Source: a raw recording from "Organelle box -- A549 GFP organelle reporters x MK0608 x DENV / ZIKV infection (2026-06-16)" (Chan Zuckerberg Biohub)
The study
Live A549 human lung adenocarcinoma cells, each well carrying one GFP organelle marker (SEC61B, TOMM20 or G3BP1) and one mCherry virus reporter, are filmed uninfected or with dengue or Zika virus, with MK-0608 (an inhibitor of viral genome replication) or its solvent DMSO.

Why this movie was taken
It is one of 16 fields of well C6, Zika virus with DMSO and no antiviral; the other wells with this marker are uninfected or MK-0608-treated (30 uM). It was not chosen for what it shows. Top left: GFP-tagged G3BP1, a stress granule marker. Top right: label-free phase, one plane. Bottom left: mCherry pAL17, a Zika translocation sensor; from general knowledge, such sensors are anchored in the endoplasmic reticulum and move into the nucleus once cut by the viral protease. Bottom right: merge, GFP green, mCherry magenta. Four frames, at 0, 6, 12 and 18 h after the first; filming began a few hours after virus was added (dose not given). 0.353 µm per pixel. GFP is a maximum projection that may not span the whole cell depth; gamma 0.7, fixed contrast, bright parts can saturate; bleaching, drift and focus are uncorrected. Cells can move, divide or detach unseen between frames.

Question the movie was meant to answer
Do the distributions of G3BP1 and the sensor, and the cells' appearance, change over 18 h with Zika virus and no antiviral, and if so when and in which cells?

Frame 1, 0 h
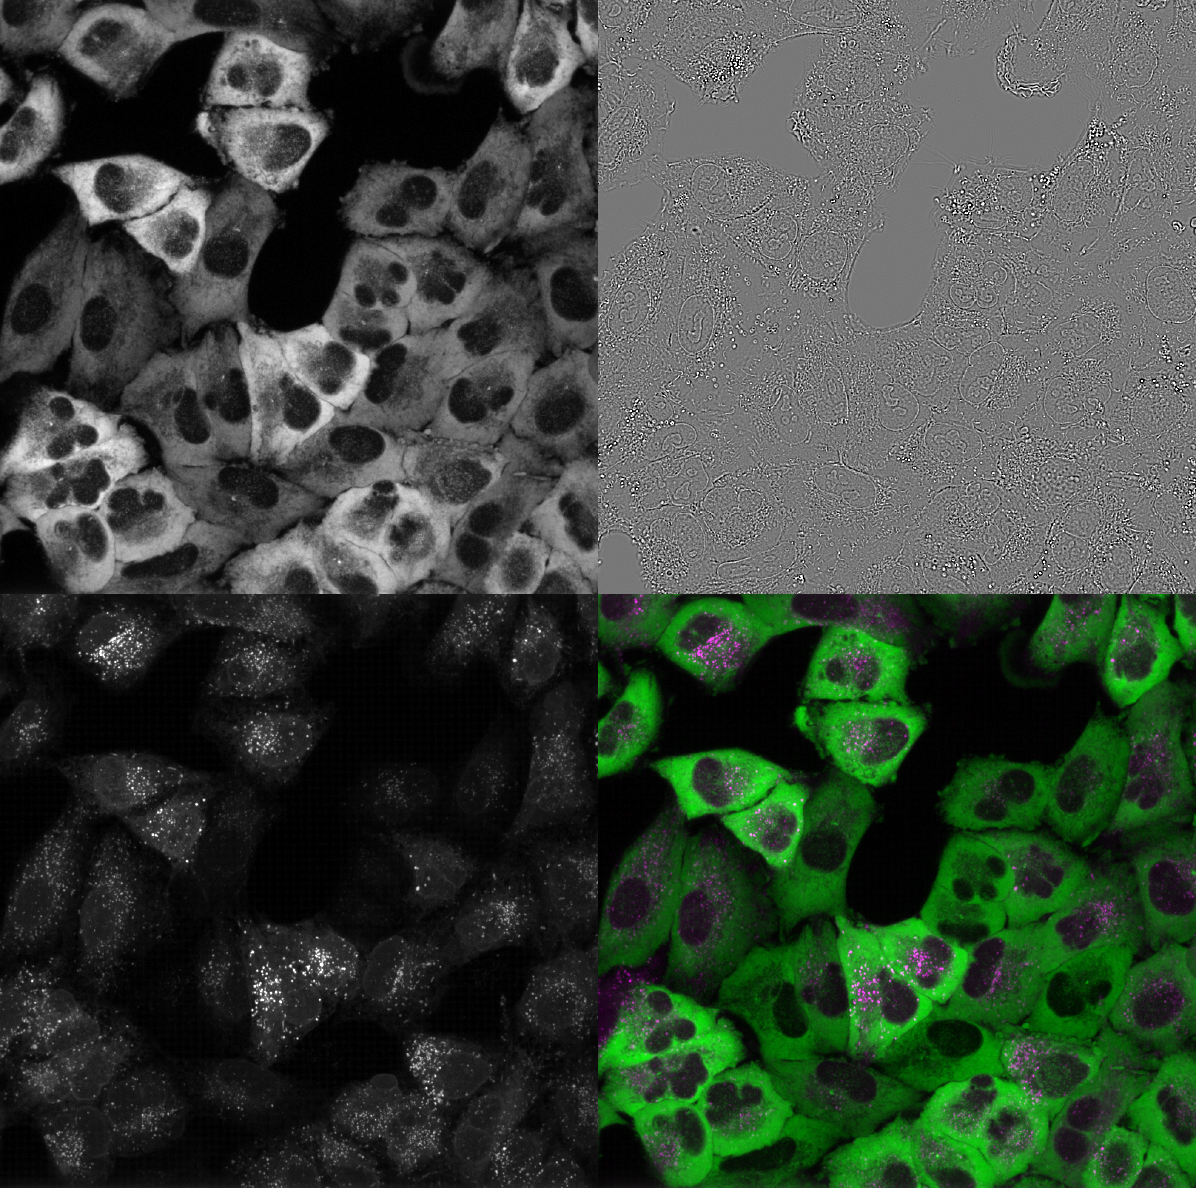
These A549 cells are lung epithelial cells being watched for two responses to Zika virus. G3BP1 is an RNA-binding protein that normally stays dispersed in the cytosol; when translation initiation stalls, it condenses with untranslated mRNA into stress granules. In other work, Zika often blunts that response and uses G3BP1 for its own replication. The sensor reports a different step: Zika replicates on ER membranes, where its NS2B-NS3 protease should cut the tether and free mCherry to enter the nucleus. With only DMSO present, nothing restrains genome replication.

At this point the cells look unstressed and show no clear sign of protease activity. G3BP1 fills the cytoplasm smoothly and is largely excluded from the nuclei, without the large, bright granules of a stress response; its differing level between neighbours probably reflects reporter expression. The sensor is weak and uneven, mostly in puncta beside the nucleus over a faint haze, and no nucleus stands out as filled with it. Such puncta are not a typical ER pattern and may be sensor collected in lysosomes or aggregates. Most cells are spread and attached, several with lobed or multiple nuclei, which may predate infection. Virus could already be inside some cells, too early for the sensor to reveal.

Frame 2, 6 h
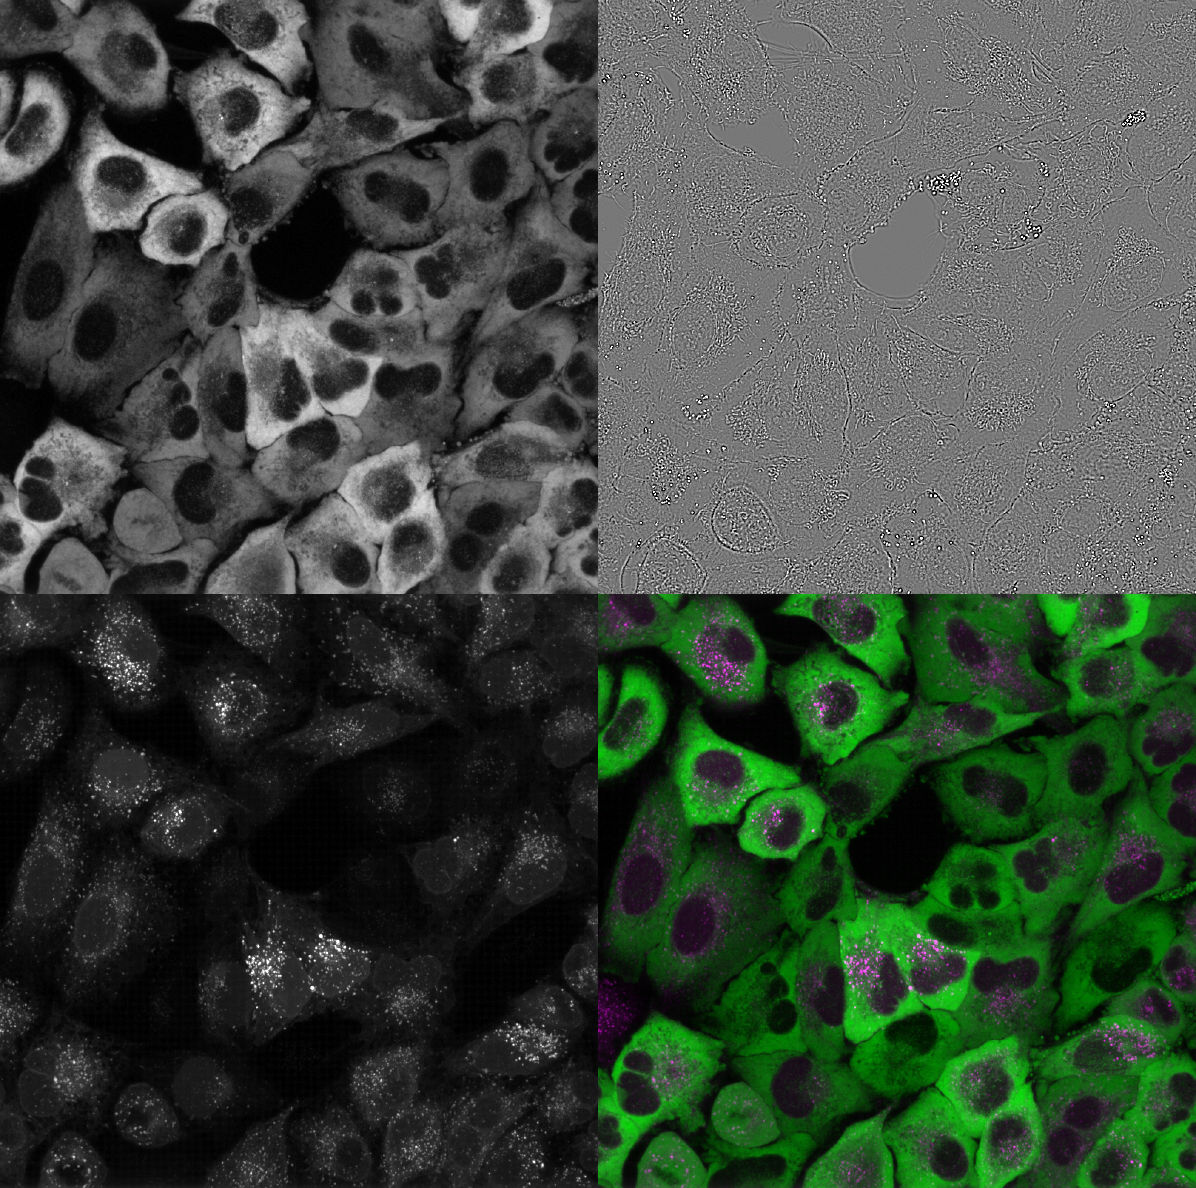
The cells are still behaving like a healthy, growing epithelium, with no clear sign that infection has taken hold. They have crawled and spread into the open space, shrinking the central gap to a small hole. Two cells near the lower left have rounded up and are probably in mitosis: G3BP1 now extends through the cell interior with no dark nucleus, as expected once the nuclear envelope breaks down, and a faint central band may be aligned chromosomes. That spread is therefore unlikely to be a stress response.

G3BP1 elsewhere remains smooth and cytosolic, without stress granules. This fits either little stress or viral suppression of granules, and cannot separate them.

The sensor stays mostly in puncta beside the nucleus. A few nuclei, including one in a brightly G3BP1-expressing cell left of the gap, carry a slightly clearer even haze, possibly early protease cleavage, but basal leakage or focus could produce it. If it is cleavage, those nuclei should brighten further.

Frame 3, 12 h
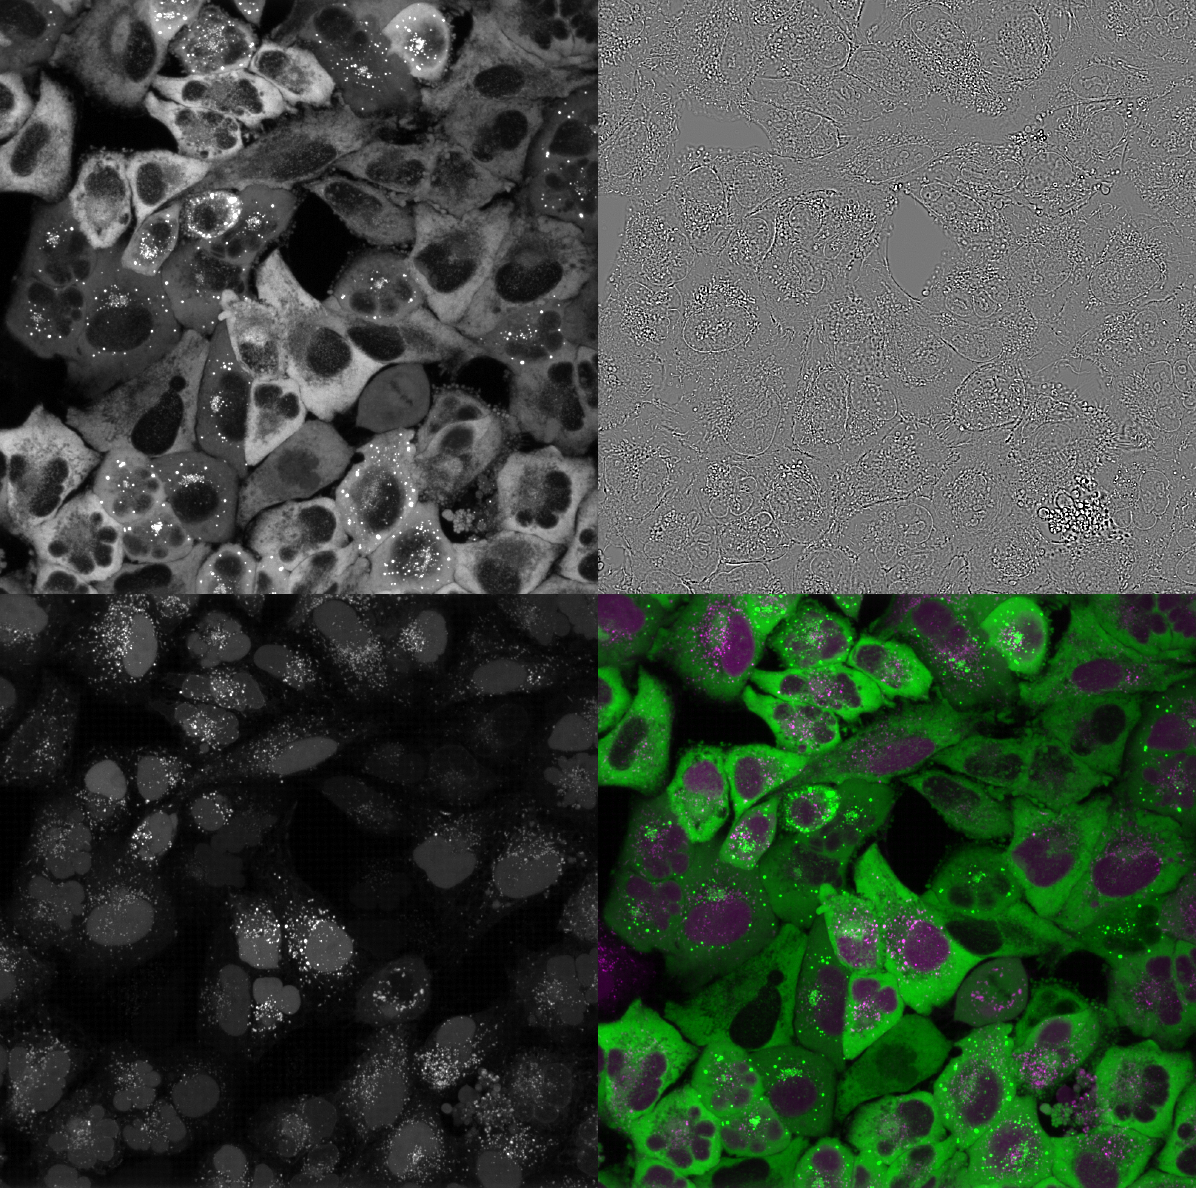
Zika's protease now appears active in many cells, and part of the population has condensed G3BP1. The sensor fills about half of the nuclei at more than twice the level of the surrounding cytoplasm. In the large, trackable cell at the left, nuclear signal has more than doubled since 6 h; its earlier haze was hardly above that at 0 h, so cleavage there became clear only in this interval. Where two brightly G3BP1-expressing cells lay at 6 h there are now smaller cells, probably their daughters, with well-filled nuclei. Perinuclear puncta persist.

The large cell has also gained G3BP1 foci, which many others now carry beside the nucleus and out toward the edge. Viral double-stranded RNA could have activated PKR and formed stress granules, or RNase L, which in A549 cells given synthetic double-stranded RNA produces small G3BP1 bodies instead (PMC7008361); this marker cannot distinguish them. The responses do not always coincide: cells right of the gap have sensor-filled nuclei but smooth G3BP1. A lobed-nucleus cell beside the gap has foci and only faint sensor, but it was already faint at 0 h, and what it has is now concentrated in its nuclei, which fits low expression rather than absent protease.

One cell at lower right has broken into blebs, probably dying, while another, rounded with a central chromosome-like band, is probably dividing.

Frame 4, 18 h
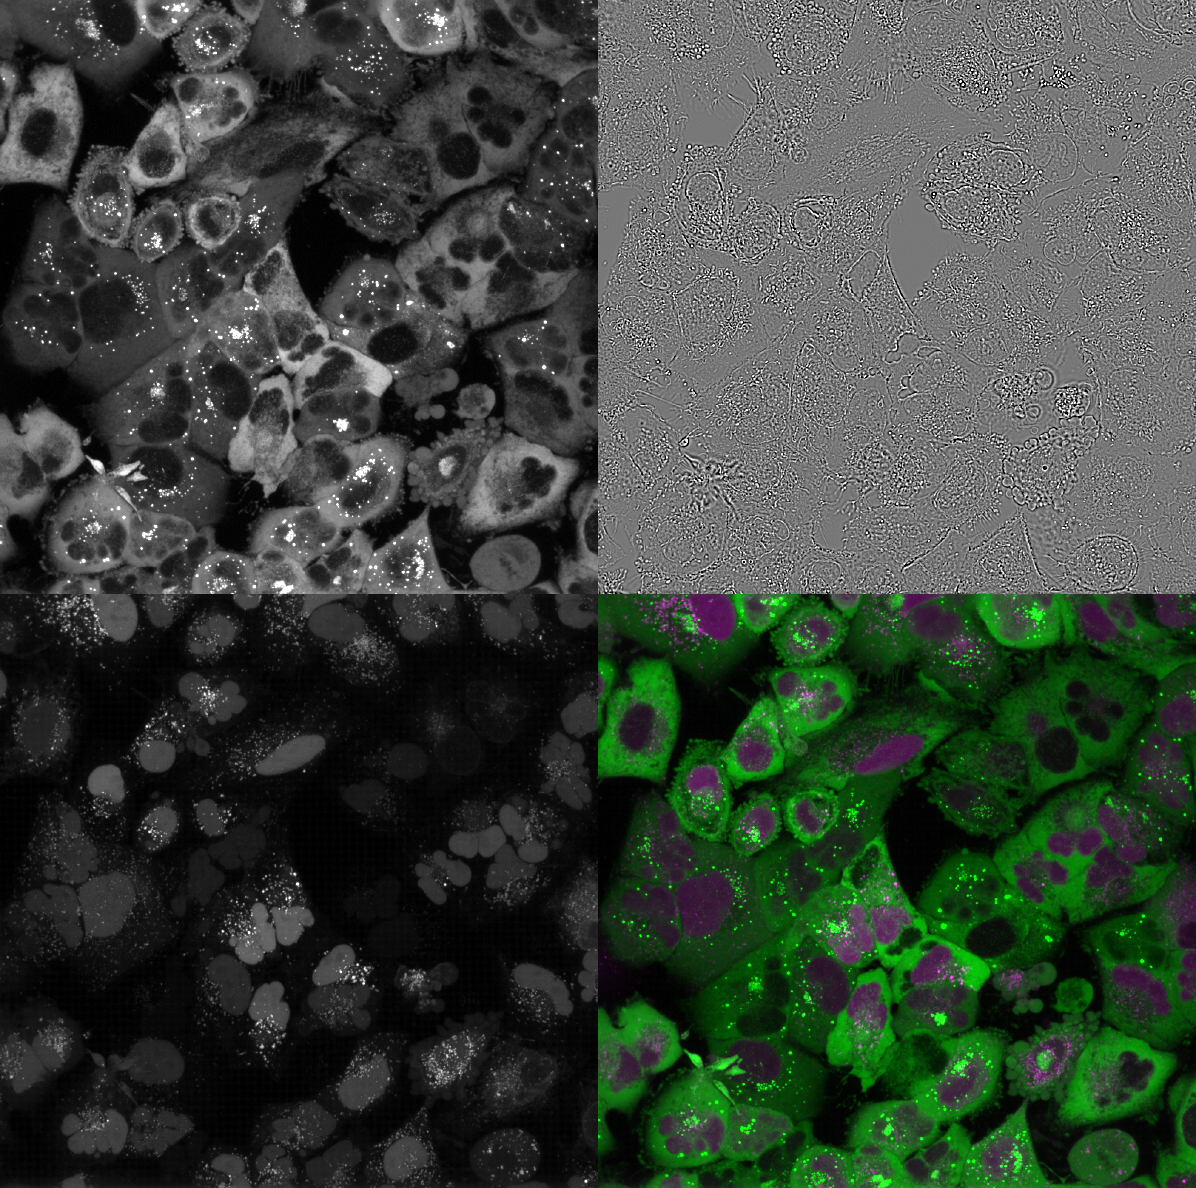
Zika's effects are spreading through the culture, with more cells condensing G3BP1 and more showing damage. The dispersed G3BP1 pool has also dimmed by roughly a fifth since filming began, perhaps through condensation or reduced protein synthesis; uninfected wells filmed in the same way do not dim. The timing varies. One small cell just above the large trackable cell already had a sensor-filled nucleus at 12 h but smooth G3BP1; it now has foci and a knobbly edge, so condensation can follow detectable protease activity. A small rounded cell nearby has lost most of its ring of granules, suggesting the response can reverse, although dying could also disperse them. The large trackable cell keeps both its foci and its nuclear sensor.

Right of the gap, where two cells had oval or kidney-shaped sensor-filled nuclei at 12 h, there are now several strongly lobed ones, perhaps after abnormal division. Most sit in smooth cytoplasm, but one adjoining cell carries foci. Cells bordering the gap have foci and faint sensor, yet that sensor is concentrated in their nuclei, so low expression probably hides protease activity.

Toward the lower right, one cell has shrunk around a bright G3BP1 core amid blebs, with fragments nearby, probably dying. Another rounded cell with a chromosome-like band suggests division continues. Uninfected wells show neither foci nor filled nuclei, tying both to Zika, but one blebbing cell there means individual deaths cannot be.

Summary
Zika replicates on ER membranes, where its protease should cut the sensor's anchor and release mCherry into the nucleus. Separately, infected cells can sense viral RNA, which condenses G3BP1 into granules. At 0 h, G3BP1 was smooth and cytosolic and the sensor was mainly in perinuclear puncta. At 6 h, the cells had spread and two were probably in mitosis; a few nuclei carried a slight sensor haze, but no clear granules had formed. By 12 h, the sensor filled about half the nuclei and a subset of cells held G3BP1 foci. By 18 h, foci were more widespread and the dispersed G3BP1 dimmer, while blebbing and fragments pointed to some death. One small left-hand cell acquired foci after its nucleus had filled with sensor, and a small neighbour lost most of its granules. Other sensor-positive cells kept smooth G3BP1. Some cells with foci had only faint sensor, but it was concentrated in their nuclei. Protease activity therefore often appears without condensation, whereas foci with faint sensor probably reflect low reporter expression.

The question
Yes, all three change. Clear nuclear sensor filling and G3BP1 foci first appear at 12 h, so both began between 6 and 12 h in the cells that show them; the 6 h haze is only suggestive. That fits other A549 work, where a similar Zika reporter entered nuclei from about 8 to 12.5 h after infection (PMC5850402), given a start a few hours after virus was added. The large left-hand cell shows both at 12 and 18 h, the small left-hand cell shows sensor first, and cells right of the gap show sensor with smooth G3BP1. Another field of this well follows the same course. Three uninfected fields, with DMSO or MK-0608, show no foci or broad nuclear filling through 18 h, so both changes are tied to Zika. In one Zika field with MK-0608, clear filling and foci appear only at 18 h, and the filling is weaker, which fits a delay when genome replication is inhibited. Blebbing affects individual cells at 12 and 18 h while others still round up as if dividing; because an uninfected field also has a blebbing cell, these deaths cannot be assigned to virus. Most cells cannot be followed confidently across six-hour gaps.

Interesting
First, G3BP1 foci differ: some cells hold scattered small foci, others coarse clusters beside the nucleus, especially at 18 h. They could be RNase L-dependent bodies, which parental A549 cells form in response to synthetic double-stranded RNA (PMC7008361), PKR-dependent stress granules, or stages of coarsening. In other A549 work, Zika activated PKR's target eIF2α without arresting translation (PMC10653888), so stalled translation is not assured. The difference in foci is visible; its meaning is a guess. RNase L or PKR knockouts, cycloheximide and TIA1 staining would help.

Second, many nuclei are strongly lobed or multiple, and such cells seem more prominent late. They are also common in uninfected fields, so the line, its reporters or culture conditions can produce them without virus. Two cells right of the gap appear to go from oval to lobed nuclei between 12 and 18 h, but that could be an abnormal division unrelated to Zika. Counting nuclei across wells, with frequent imaging of a chromatin marker, would test whether infection adds to it.

Third, sensor puncta persist beside filled nuclei, including in the large left-hand cell, and uninfected cells have them too. They may be a lysosomal or aggregated pool that the protease cannot reach; this is moderately likely. Lysosome staining and a cleavage-resistant sensor would test it.

